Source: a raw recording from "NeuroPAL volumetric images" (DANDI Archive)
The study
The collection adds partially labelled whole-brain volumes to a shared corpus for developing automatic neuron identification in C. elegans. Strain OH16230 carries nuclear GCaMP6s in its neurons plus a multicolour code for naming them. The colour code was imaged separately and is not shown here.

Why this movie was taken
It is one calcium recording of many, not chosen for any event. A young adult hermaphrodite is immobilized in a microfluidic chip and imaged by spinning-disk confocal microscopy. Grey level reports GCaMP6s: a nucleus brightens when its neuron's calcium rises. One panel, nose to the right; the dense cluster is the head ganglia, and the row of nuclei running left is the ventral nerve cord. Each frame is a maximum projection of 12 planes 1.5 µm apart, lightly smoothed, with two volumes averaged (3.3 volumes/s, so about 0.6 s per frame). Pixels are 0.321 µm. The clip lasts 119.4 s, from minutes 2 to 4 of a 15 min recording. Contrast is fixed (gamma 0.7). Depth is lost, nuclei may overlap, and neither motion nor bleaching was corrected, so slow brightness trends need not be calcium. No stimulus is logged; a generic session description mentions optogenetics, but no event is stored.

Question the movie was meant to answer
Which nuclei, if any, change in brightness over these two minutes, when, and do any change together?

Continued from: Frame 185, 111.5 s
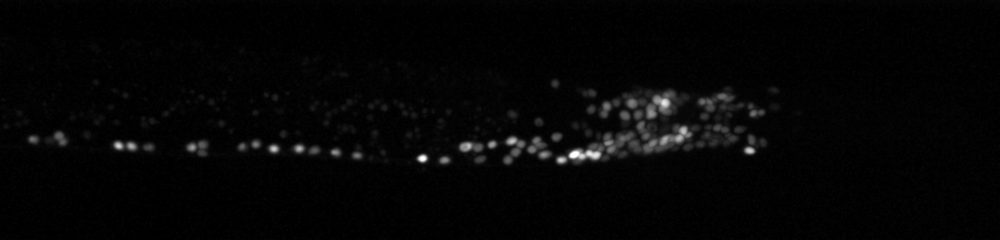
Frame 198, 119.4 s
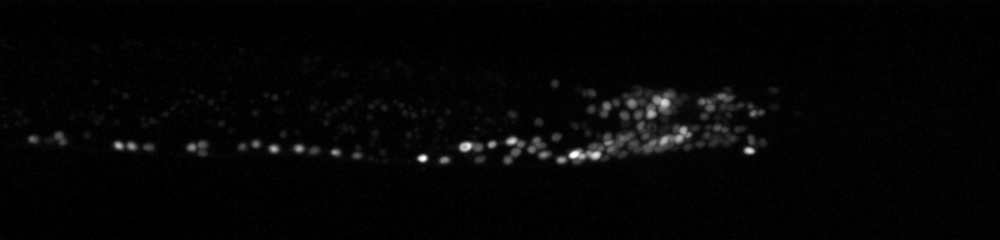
The early-ramping cord neuron begins a fourth calcium episode while the network stays in its post-switch state. Its signal turns upward near 111 s, climbs slowly at first, then faster after about 116 s to become one of the brighter cord cells by 119.4 s, with the nucleolar centre still dark inside it. Its close neighbours mostly hold steady, so this is the cell's own rise. It starts about 44 s after the third ramp, against 28 s between the second and third, so the repeats are irregular. Like the second, this ramp begins roughly ten seconds after a switch back, which suggests release from the raised state as much as a private rhythm. The clip ends too soon to test whether a third network switch follows; so far two of three ramps preceded one.

In the retrovesicular ganglion, the rear member of the bright pair loses calcium mostly by 115.2–117.0 s while its broader partner stays bright. The small cell behind it fades more gradually. This further drop again shows separate bouts within a sustained state, probably from withdrawn excitation. The brightest neuron and the isolated cord neuron both stay high, so no new switch is evident.

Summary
These neurons form two opposing groups of roughly twenty nuclei each, spread through the head ganglia and interleaved along the ventral cord, probably sharing synaptic and gap-junction drive. Depolarization admits calcium, and nuclear GCaMP6s reports it with delay. From about 12.7 s, one group charged together: the rear dorsal pair, ventral ganglion cells, scattered cord cells and the posterior pair. The brightest dorsal and retrovesicular cells and intervening cord cells lost calcium. The network switched back from about 26–31 s, then held that state for nearly a minute. The raised state returned at about 86 s, held to about 96 s and reversed by 103 s, with slower head cells following by about 112 s. Two cells, one below the brightest dorsal neuron and one beneath the brightest retrovesicular neuron, led both raised states by about two seconds. One anterior cord neuron ramped repeatedly, already climbing at 0 s and again from about 39, 67 and 111 s. The alternation resembles reversal and forward command states, with A- and B-class motor neurons following; AVA contacts A-class and AVB and PVC contact B-class cells, with reciprocal inhibition between the two circuits (PMC5780044). Without identities or movement that match remains inference.

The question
The movie answers this clearly for large changes and only partly overall. Many nuclei change, and two sets change together in opposite directions. Frames at 22.4 and 91.5 s show the raised set: the lower rear dorsal neuron, the cord cell beneath the early-ramping neuron, several mid-cord cells and the posterior pair. Frames at 0.0, 50.3 and 119.4 s show the opposite set, including the brightest retrovesicular cell and the isolated cord neuron. Bleaching or focus drift would not reverse and repeat this way, and another worm from the same collection shows a comparable opposing split. Some cells follow neither set fully: the early-ramping neuron, bright at 8.5, 50.3 and 80.6 s; the rear cell of the bright retrovesicular pair; and a dim cell below the lower rear dorsal neuron, with brief bouts near 45, 62, 68 and 77 s. Saturation, nuclear overlap and missing identities prevent a complete list, exact peaks or naming of cells.

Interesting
1. The early-ramping cord neuron repeats irregularly, with later starts 28 and 44 s apart, but it is not independent of the network. All three ramps whose start is seen began outside the raised state, and two of its three declines began within about a second of the raised state's onset. It may have its own slow rhythm that this state cuts short; in glued worms lacking premotor interneurons and B-class cells, A-class motor neurons oscillate with a cycle near 50 s (PMC5780044). The coincidence is clear, but two events cannot prove inhibition. The full 15 min, and recordings with synaptic release reduced in *unc-13* mutants, would test this.

2. The isolated neuron behind the head ganglia begins to rise about 5.5–6 s after each raised state begins; at 91.5 s it is still dim. It may integrate the state slowly or respond to a neuromodulator. Confidence is moderate, from two events. NeuroPAL naming, more switches and neuropeptide-processing mutants (*egl-3*) would help.

3. Cord neurons hold head-to-tail patterns for many seconds, with no obvious travelling wave: raised cells along the whole cord reach half of their rise within about two to three seconds, in no head-to-tail order. Immobilization may remove the proprioceptive feedback that normally propagates bending, leaving command drive dominant. The sustained pattern is clear, but its cause is a guess and slow nuclear GCaMP could hide waves. Faster cytoplasmic imaging in restrained and moving worms would test it.

